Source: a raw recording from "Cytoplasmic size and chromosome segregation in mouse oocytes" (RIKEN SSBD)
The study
The authors artificially decrease (halve) or enlarge (double) the cytoplasm of mouse oocytes, film them alongside controls, and ask whether cytoplasmic size affects the acentrosomal spindle and chromosome segregation in meiosis.

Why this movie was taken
It is one of many recordings made to compare oocytes of different cytoplasmic size. Whether this one is halved, doubled or control was not recorded, nor was the stage at the first frame. Left panel: confocal fluorescence, a maximum projection of 11 planes 4 µm apart; green (EGFP) is probably spindle microtubules and magenta (mCherry) probably chromosomes, both inferred because the archive names no markers. Right panel: transmitted light, middle plane only. Field 53 µm, so a whole oocyte may not fit; 200 frames, about 4.87 min apart, 0 to 968.7 min. Jumps of the whole field are probably the microscope re-centring on the chromosomes, so check that the same cell is still in view after each jump. Images are smoothed, gamma 0.8, with fixed contrast per channel, so a weak channel may show mostly background; bleaching is uncorrected. 28 frames are missing and black. The recording was not chosen for what it shows and may be uneventful.

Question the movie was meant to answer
How do the spindle and chromosomes in this oocyte change over time, and do the chromosomes segregate during the recording and, if so, when and how?

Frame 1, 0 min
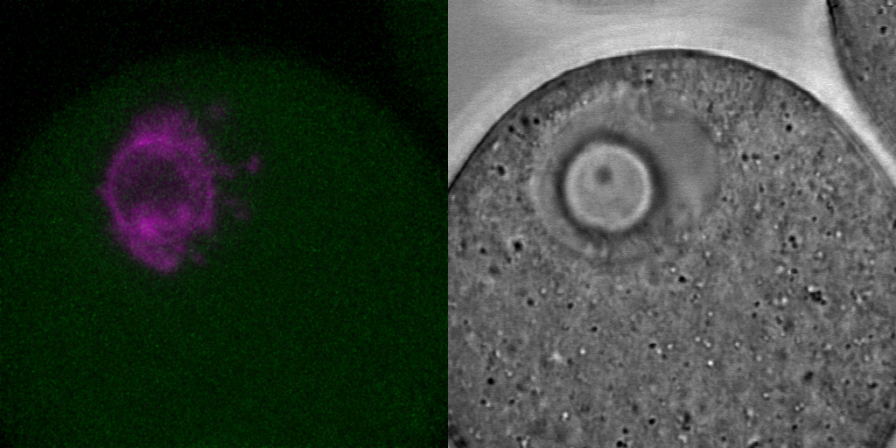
This mouse oocyte is still in prophase I, holding its paired homologous chromosomes inside an intact nucleus, the germinal vesicle. Transmitted light shows that nucleus as a smooth, granule-free zone about 22 µm wide, lying off-centre near the cortex and containing one large, round nucleolus. The presumed chromosome marker forms a ring around the nucleolus with threads and clumps reaching into the nucleoplasm, resembling the "surrounded nucleolus" state typical of full-grown, transcriptionally quiet oocytes able to resume meiosis.

The presumed microtubule marker is faint and diffuse through the cytoplasm, so no spindle exists yet. In other mouse oocytes, once Cdk1 activity rises the nuclear envelope breaks down, chromosomes condense, and many microtubule-organizing centres, without centrioles, build a spindle that gradually becomes bipolar. Homologues align, the spindle moves to the cortex, and anaphase I sends one set into a small polar body.

The experiment asks how cytoplasmic volume, which sets the supply of spindle components and dilutes nuclear factors, affects that assembly and the fidelity of segregation. The visible outline suggests a diameter near 60 µm, smaller than the usual 70–80 µm, so this may be a halved oocyte, but the cell extends beyond the field and one plane cannot settle it.

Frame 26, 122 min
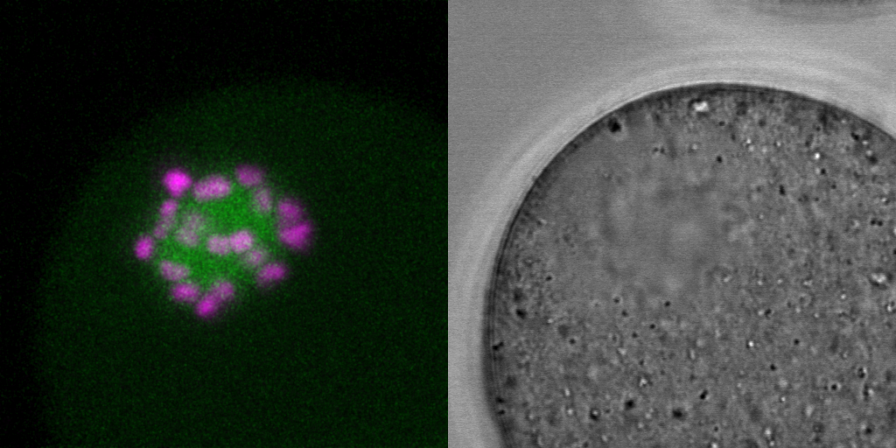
The oocyte has resumed meiosis and is in prometaphase I: the germinal vesicle broke down between about 15 and 24 min, presumably driven by Cdk1, and microtubules are now gathering around the chromosomes. The nucleus and nucleolus are still visible at 15 min; by 24 min they are gone, and the ring of chromatin has condensed into bright clumps. The field shifted over this step, but the eccentric chromosomes and neighbouring oocyte suggest the same cell.

The presumed microtubule signal rises from faint wisps at 39 min to a compact mass between the clumps by 49 min, then grows into a ball. Meanwhile the large clump loosens, and by 83 min separate bodies, probably bivalents, spread over the ball's surface. The chromosome array widens from about 17 to 20 µm by 122 min. In other mouse oocytes, microtubule growth and kinesin motors push chromosomes outward like this, which may be happening here.

No two poles or metaphase plate are evident, and nothing has segregated. The outline still fits a diameter near 60 µm.

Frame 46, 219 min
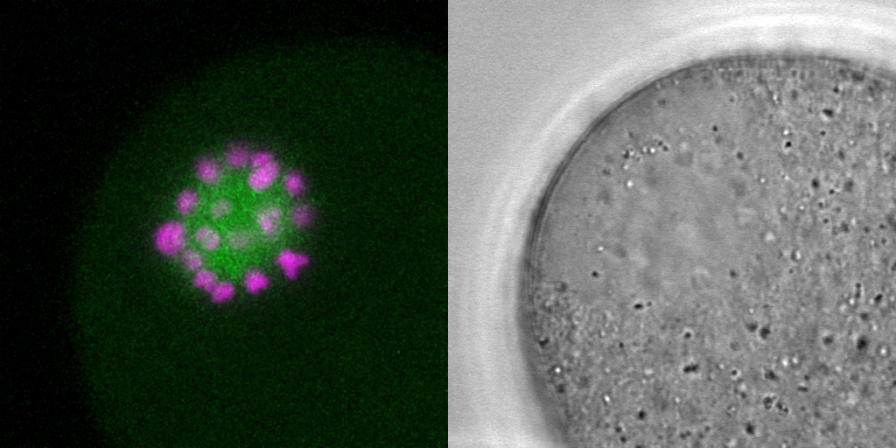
The oocyte stays in prometaphase I, about three hours after the nucleus broke down, with its chromosomes rearranging around a spindle that still has no visible second pole. The presumed microtubule mass remains a rounded ball, and the chromosome array becomes rounder while staying about 19 µm across, so the earlier expansion has stopped. Individual bodies, probably bivalents, keep shifting. By 185 min most lie at the rim, but several again overlap the middle at 204 and 219 min. This could be a spherical shell of chromosomes, or a prometaphase belt seen from near one pole, which would hide bipolarity in this projection.

The cytoplasm also reorganises: a granule-free zone around the spindle now reaches the nearest cortex, with a sharp edge by 204 min. Organelles are probably being excluded there, perhaps by actin and microtubules, though no actin is labelled. The array has not clearly moved toward the cortex, and no homologues have separated.

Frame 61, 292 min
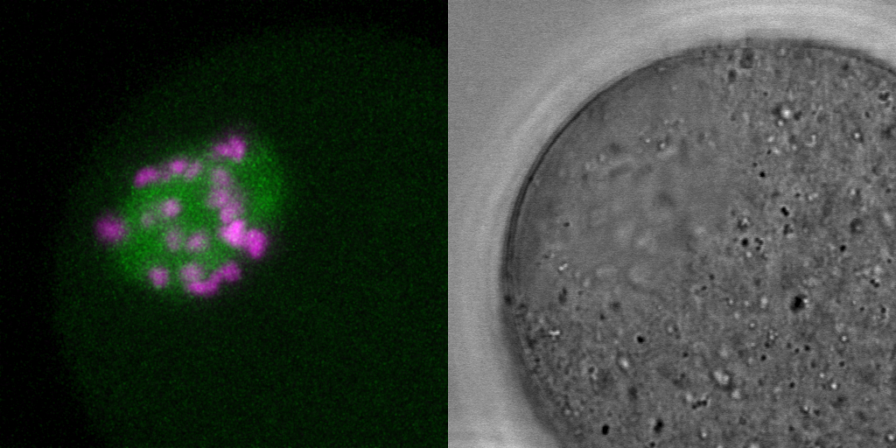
The spindle becomes visibly bipolar and briefly holds most of its chromosomes in a belt. The presumed microtubule mass stays nearly round, about 16 µm, through 248 min, lengthens from 253–258 min, and by 273–277 min is an elongated body about 23 µm long and 15–16 µm wide. Most presumed bivalents then lie in a band across its middle, between two chromosome-poor halves, with one body apart near one end at 273 min and one near each end at 277 min. In other mouse oocytes, kinesin-5 slides antiparallel microtubules apart, so a spherical spindle elongates while chromosomes form a prometaphase belt [PMC12457643]. An already bipolar spindle turning from an end-on view could contribute, so the onset is uncertain.

From 282 to 292 min the belt no longer shows and the bodies look scattered along a spindle still about 21 µm long; tilt, unstable alignment or both could do this. One body stays apart at the cortex-facing edge, probably not yet aligned rather than segregating. This end has come closer to the cortex, mostly through elongation, so migration is not established. No homologues have separated.

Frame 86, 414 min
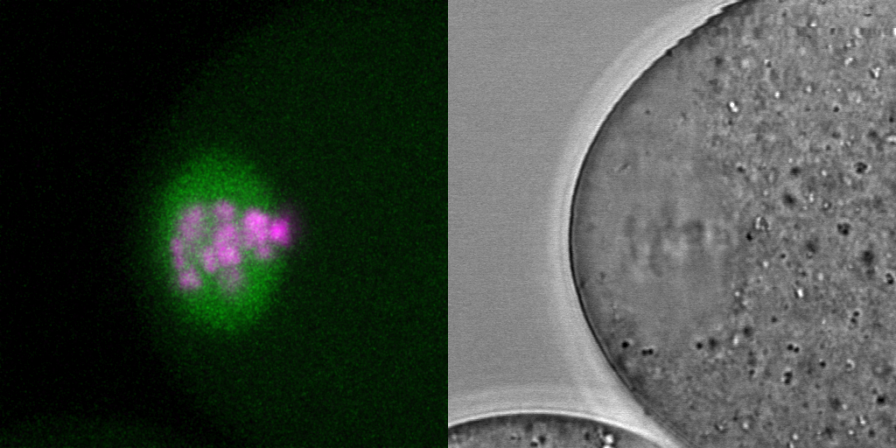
The spindle is still in late prometaphase I, and its chromosomes gather into a central band only intermittently. At 307–312 min the presumed bivalents form a broad belt; from 321 to 375 min they look scattered over a nearly round mass about 18 µm long. At 380–389 min the spindle is again oval, about 19–20 µm long, with a distinct band about 10 µm thick across its middle and a few bodies outside it. The band is lost at 394–404 min and reappears at 414 min. The belt shows mainly when the spindle looks longer, so a bipolar spindle turning in and out of side view explains much of this, although unstable poles or alignment could add to it.

At 414 min the spindle lies roughly parallel to the nearest cortex, with chromosome-poor microtubules at both ends. Kinetochore attachments and chromosome-arm motors are probably balancing bivalents between two poles. A cluster still juts out on the cytoplasmic side, so this is not a tight plate. The spindle edge now lies about 4–5 µm from the cortex, compared with 6–7 µm at 292 min, so it may be drifting outward, though whole-cell rolling could contribute in projection. No homologues have segregated.

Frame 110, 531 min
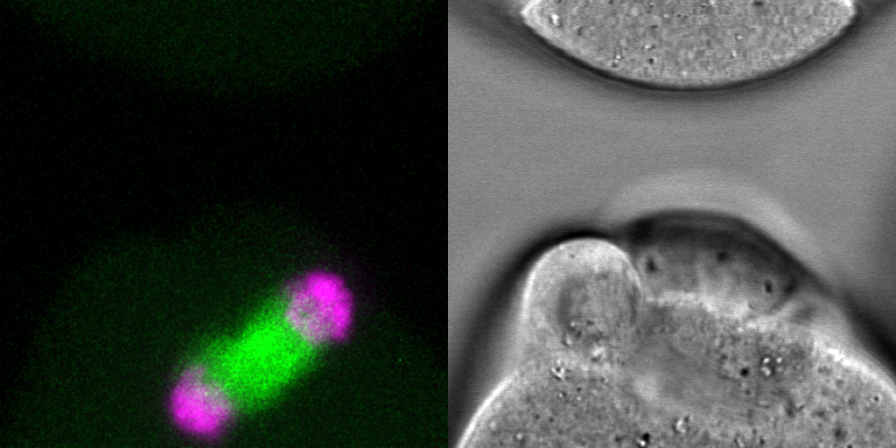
The oocyte has aligned its presumed bivalents and then entered anaphase I, separating them into two sets. A plate about 15 µm across and 7 µm thick already stands across the spindle at 419 min; it loosens and tightens repeatedly, with two stragglers on its cytoplasmic side at 453 min and a straight band about 17 µm across at 472 min. The spindle stays oval and about 20 µm long, so bipolarity is now stable. It also lies closer to the cortex, about 2–3 µm beneath it by 492–511 min, as expected of migration, though projection makes the distance approximate.

At 511 min the chromosomes form one broad mass; at 516 min two sets have centres about 11 µm apart, so anaphase began within that interval. Presumably APC/C activated separase, which cleaved the cohesin holding homologues together. The sets separate at about 1.3 µm/min to 17 µm by 521 min, then reach 18–19 µm by 526–531 min. One body lies slightly apart from its set at 516 min but no longer at 521 min.

The presumed microtubule signal becomes brightest midway between the sets, as expected of a central spindle. The cortex above the spindle flattens at 516 min and bulges in two places by 521 min, probably through actomyosin contraction. The bulges cannot yet be assigned to a polar body, and cytokinesis is incomplete.

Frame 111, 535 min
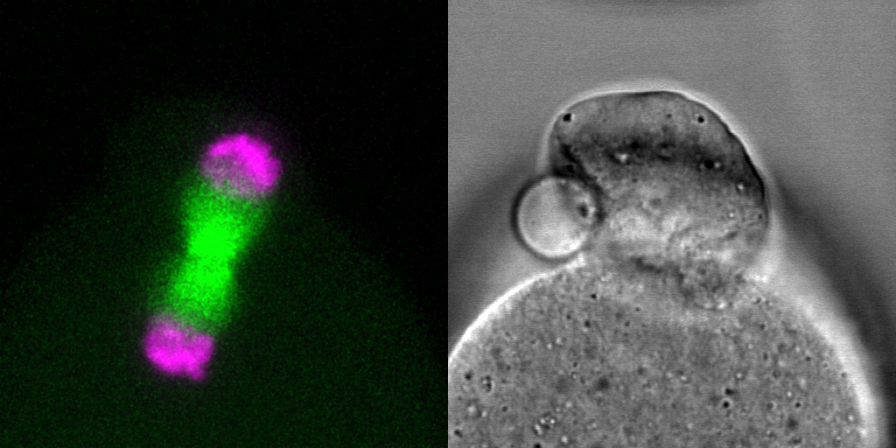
The oocyte is in late anaphase I and is delivering one set of homologues into a forming polar body. In about 5 min the sets move from 18–19 to about 23 µm apart, with no laggard evident. This fits anaphase B, with antiparallel microtubules sliding in the central spindle, though part of the gain could be projection because the spindle turns at the same time. It swings by about 30°, from oblique to nearly perpendicular to the cortex, carrying the outer set into the larger bulge while the other stays in the oocyte. Uneven cortical contraction or actin-driven flow could produce this turn, but neither is labelled.

The larger bulge is therefore the likely first polar body. The smaller, now spherical one contains no detectable chromosomes and is probably a cortical bleb.

The midzone narrows from about 8 to 6 µm near the bulge's base, suggesting that an actomyosin ring is compressing it. Microtubules still cross this waist, so cytokinesis is unfinished. The bulge is already about 25 µm wide, perhaps because the spindle is long relative to this cell: in other mouse oocytes, large polar bodies can form even from spindles close to the cortex, and a long anaphase spindle leaves its midzone deep inside [PMC6168559].

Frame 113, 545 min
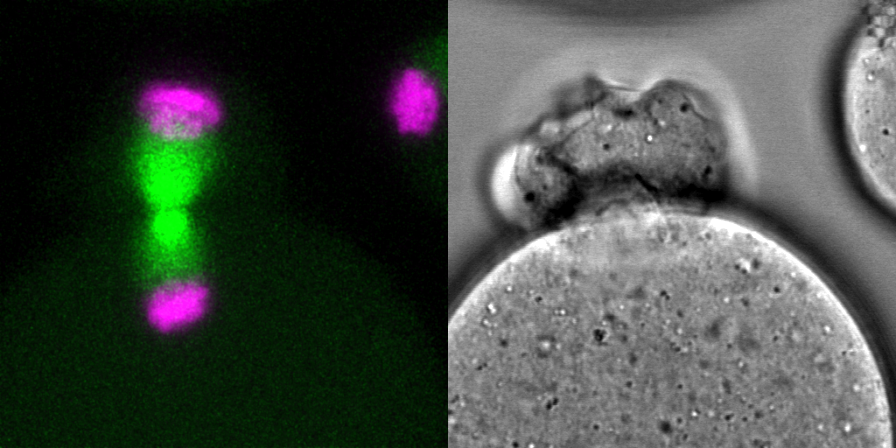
The oocyte is in telophase I, with the cytokinetic furrow closing around the central spindle. The two homologue sets hold steady about 23 µm apart from 535 to 545 min, so spindle elongation has at least paused in projection. The presumed microtubule bundle narrows at its waist to roughly 4 µm and gains a dim band at its middle, faint at 540 min and clear by 545 min, between two bright cones. This looks like an early midbody: the dense antiparallel overlap may exclude the microtubule marker. The waist lies at the boundary where the oocyte's cortex has rounded up beneath the polar body, as expected of a contracting actomyosin ring. Microtubules still bridge it, so abscission has not been shown.

The spindle finishes its turn and now stands perpendicular to the cortex. One set lies in the polar body, supporting that assignment, and the other, more compact set stays in the oocyte, with no laggard evident. The polar body flattens and becomes lobed, suggesting its cortex is still contracting. The extra chromosome mass belongs to a neighbouring oocyte.

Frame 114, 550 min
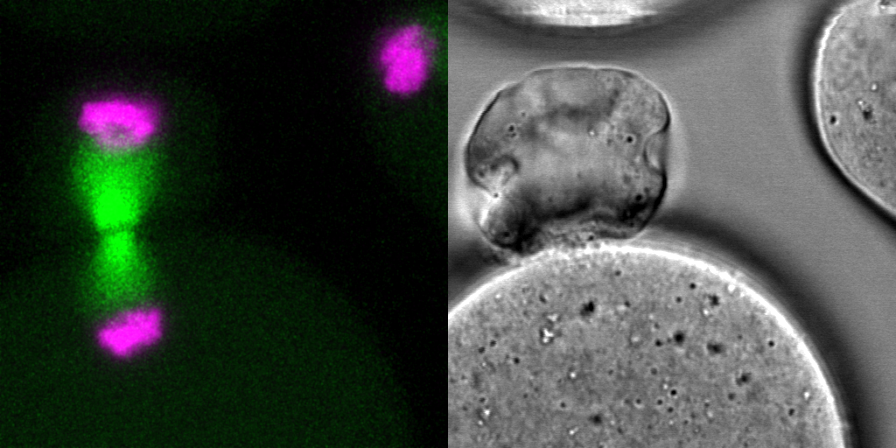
The oocyte remains in telophase I, and its polar body is changing shape into a more compact cell. Its outline shrinks from about 28 to 24 µm wide while growing taller, and the broad lobes give way to notches beside the oocyte and smaller folds, so cortical contraction is probably continuing in a different pattern. The small chromosome-free bleb is no longer a separate sphere in this plane; it may have been retracted or may have moved out of focus, since transmitted light shows one plane only.

The dim band in the presumed microtubule signal is now a thin, sharp line, consistent with a maturing midbody whose dense overlap excludes the marker. The oocyte-side cone thins beside it, but the waist is not clearly narrower, so the furrow may be limited by the packed bundle. Abscission remains unproven.

The sets now lie about 25 µm apart, so anaphase B is still lengthening the spindle after its pause. The polar body set looks ring-like, presumably chromosomes arranged around the spindle axis; both sets remain condensed, without visible laggards.

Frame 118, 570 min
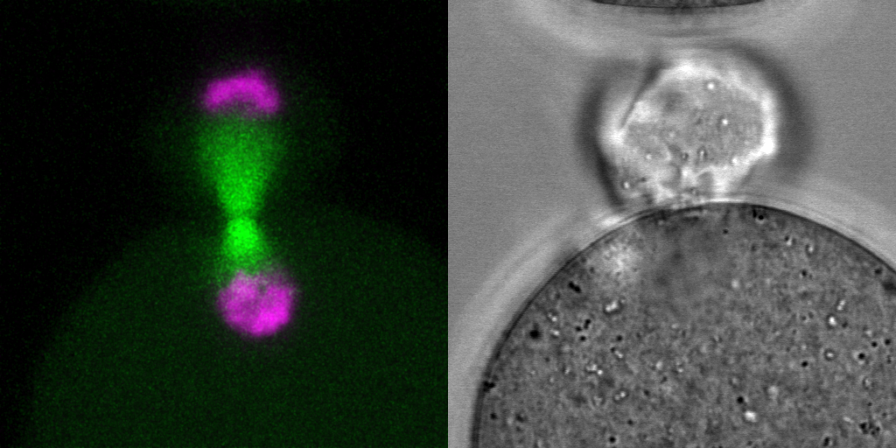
The oocyte is still in telophase I, and the furrow keeps tightening while the retained chromosomes begin to rearrange. The presumed microtubule bundle narrows at its waist from about 4 to 3 µm, and its dim line becomes harder to see. Microtubules still cross it, so abscission remains unproven.

Anaphase B continues first: the sets move to about 28–29 µm apart by 555–560 min. By 570 min they are only about 25 µm apart in projection, mostly because the oocyte set lies nearer the midbody. That set also changes from a compact bar to a dimmer, mottled disk about 9 µm across. It has probably turned face-on, but loosening of the chromosomes may contribute. In other mouse oocytes, retained chromosomes next build a meiosis II spindle; no new spindle is visible here. Spindle tilt could also explain the apparent shortening.

The polar body folds deeply again at 555–560 min before appearing more compact, so its cortex is still contracting.

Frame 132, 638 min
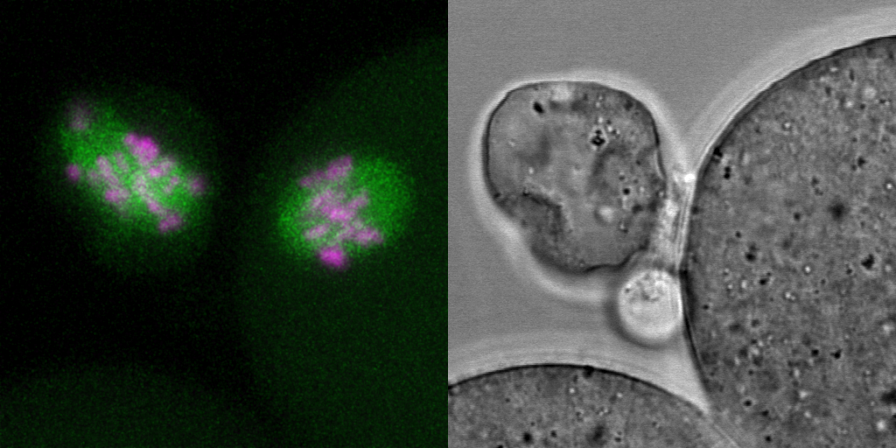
The oocyte has left meiosis I and is assembling a meiosis II spindle, and its polar body is assembling one too. The midbody bundle is still bright at 589 min, fades by 594 min and is undetectable by 604 min. Microtubules probably depolymerise there and regrow around the chromosomes as Cdk1 activity recovers. By 638 min no microtubules span the gap between the cells, so cytokinesis is probably complete, though a thin bridge could escape detection.

The retained set loosens into an open arc by 594 min, and by 618 min it is spread over an oval microtubule mass about 17 µm long, 15 µm at 638 min. Its separate condensed bodies are probably dyads, with no intervening nucleus seen. They are not yet on a tight plate. The polar body, about 21 µm wide, presumably inherited enough cytoplasm to do the same.

The two sets close from 25 to 11 µm apart in projection by 589 min and then separate again to 21 µm by 599 min as the polar body swings round to the oocyte's side. That favours tilt as the cause of the shortening at 570 min. The small sphere beside the polar body may be a shed fragment.

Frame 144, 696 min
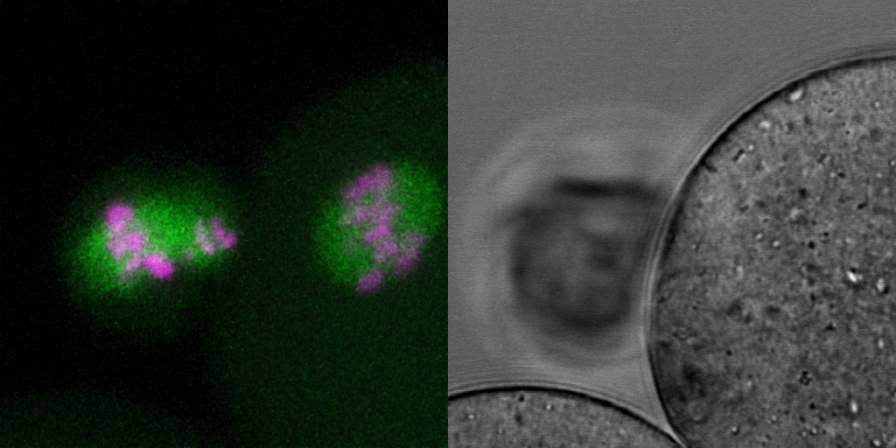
The oocyte's meiosis II spindle has become clearly bipolar and gathered its presumed dyads into a loose belt. From 657 min, and clearly by 677–686 min, they lie between two microtubule-rich halves; at 696 min the belt spans about 13 µm but is still ragged. Kinetochore pulling and chromosome-arm motors are probably balancing the dyads between the poles. No sister chromatids have separated. In other mouse oocytes, cytostatic factor holds APC/C in check at this stage until fertilisation.

The polar body's spindle behaves less regularly. Its chromosomes scatter along an elongated microtubule mass until about 667 min, then most form a band by 686 min, leaving a few near the oocyte-facing end. By 696 min the unequal groups lie about 10 µm apart. Failed alignment seems likelier than anaphase, though an abnormal division remains possible.

The oocyte spindle also looks farther from the visible cortex while the polar body drops out of focus, so the cells may have rolled; inward migration is not established.

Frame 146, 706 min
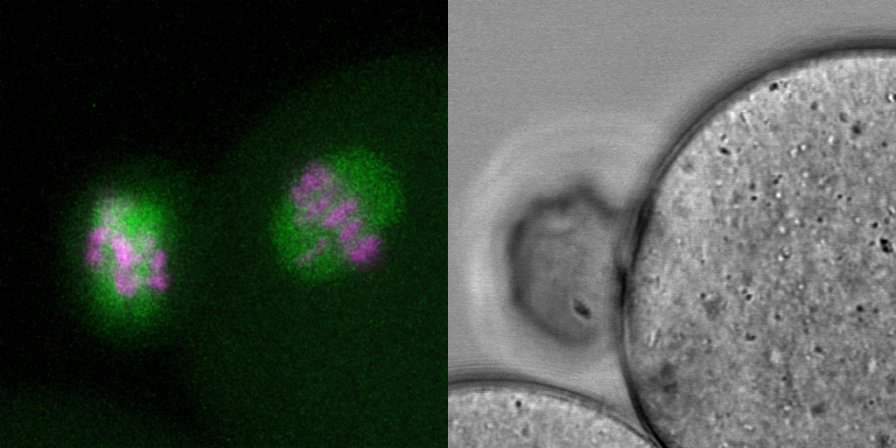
The oocyte's meiosis II spindle is still aligning its presumed dyads, which now form a more ordered but incomplete metaphase belt. The spindle axis itself changes by less than 10°, but the belt swings by nearly 30° and now lies almost square across it, between two microtubule-rich halves, so the dyads have probably shifted along the spindle. Several appear as short rods along its axis, perhaps stretched by sister kinetochores pulling toward opposite poles. One thin rod lies off the belt in the half nearer the polar body, probably still congressing; with no matching set opposite it, this is not anaphase. No sister chromatids have visibly segregated.

In the polar body, the two chromosome groups separated at 696 min now overlap in one irregular cluster, within a microtubule mass turned roughly parallel to the oocyte surface. That mass also looks shorter, about 17 against 20 µm, so the spindle has probably tilted toward the viewer; the groups may only be overlapping, and their reunion is not established. The unequal groups still favour failed alignment over anaphase. The polar body's outline is folded again, suggesting its cortex remains contractile.

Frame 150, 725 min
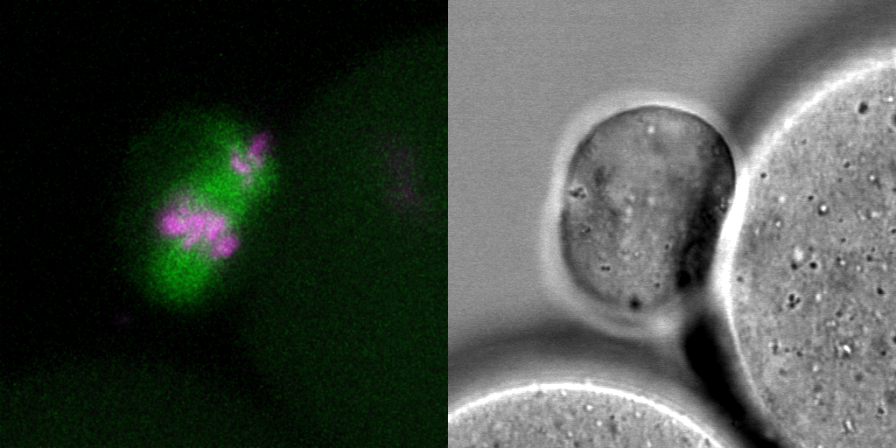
The polar body's spindle has become clearly bipolar and pulled most of its chromosomes into a metaphase-like plate, but it leaves a small group behind at one pole. That group is already apart at 711 min. By 716 min the rest form a tight band about 10 µm wide across a spindle roughly 22 µm long, with the stragglers about 11 µm away. At 725 min the plate is slightly looser and the spindle has turned about 40°, bringing the stragglers toward the oocyte-facing cortex. The unequal groups, with no matching set at the opposite pole, strengthen the case for failed congression over anaphase; the stragglers are probably attached to only one pole.

In the oocyte, the belt persists through 716 min and the stray rod is no longer distinct, so it probably aligned or was hidden by rotation. By 725 min only a faint chromosome trace remains because focus has shifted to the polar body, so this is not spindle loss. The polar body's outline looks smooth at 725 min, so its cortical contractions are intermittent rather than constant.

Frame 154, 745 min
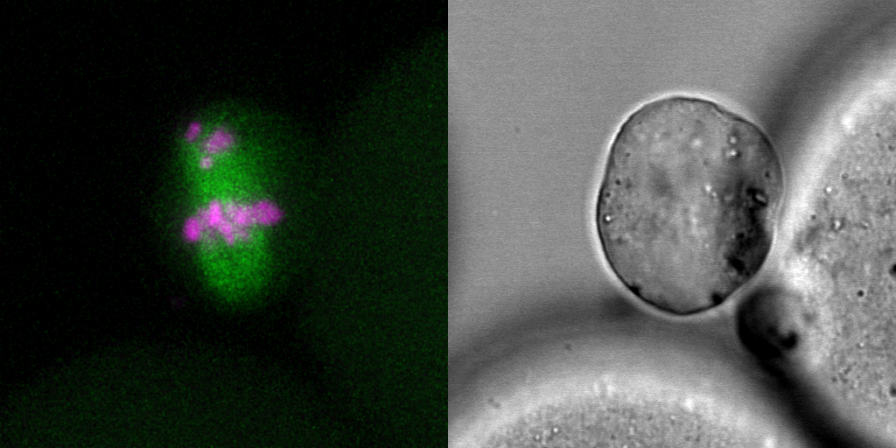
The polar body's spindle holds a metaphase-like state without correcting its alignment error. Its main plate tightens into a nearly straight band about 12 µm across by 745 min, while the stragglers stay near the same pole, still about 10 µm away. This small group resolves into at least three bodies from 735 min, with no matching set opposite, so persistent failed congression remains likelier than anaphase. Stable attachment to one pole could hold them there.

Plate and stragglers swing together by about 35–40°, mostly after 735 min, carrying the stragglers away from the oocyte-facing cortex. The spindle or the whole polar body has turned. The cortex folds on both sides at 730 min and then smooths gradually, so its contractions come and go.

A sphere about 8–9 µm wide, without detectable chromosomes, persists beside the polar body, supporting a shed cytoplasmic fragment. The oocyte's own chromosomes are now outside the imaged volume, so their state cannot be judged.

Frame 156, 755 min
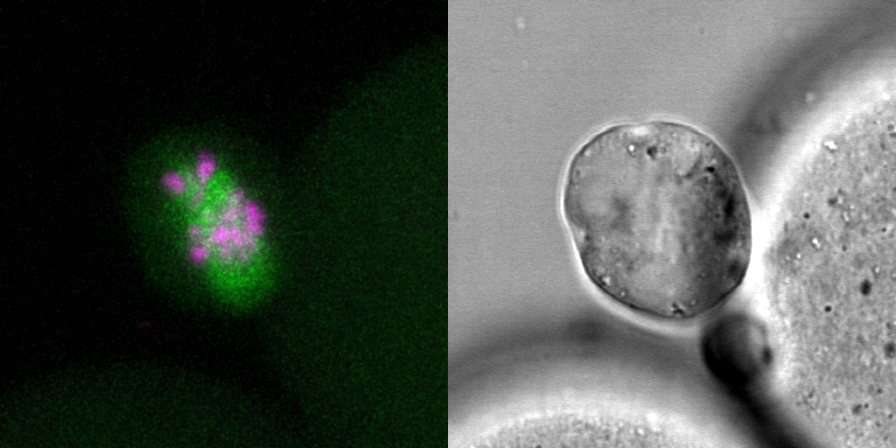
The polar body still holds its metaphase-like spindle with the stragglers uncorrected, and it is rolling as a whole while its cortex contracts. Two dents appear by 750 min on either side of the straggler-bearing end. By 755 min they have moved around the outline by roughly 25–30°, in the same direction as the spindle's turn of about 20°, which favours rotation of the whole cell over rotation of the spindle inside it.

The main plate opens into a loose cluster of separate bodies, the straggler gap falls from about 10 to 8 µm, and the presumed microtubule mass looks shorter, about 24 to 19 µm. Together these suggest that the spindle has tilted toward the viewer, exposing the plate's face, rather than true congression or anaphase; slight loosening of the plate remains possible.

The dents may be actomyosin contraction stimulated by nearby chromosomes, as chromatin does in other mouse oocytes, but they do not deepen into a furrow. No sister chromatids have visibly separated, and the oocyte's own chromosomes remain out of view.

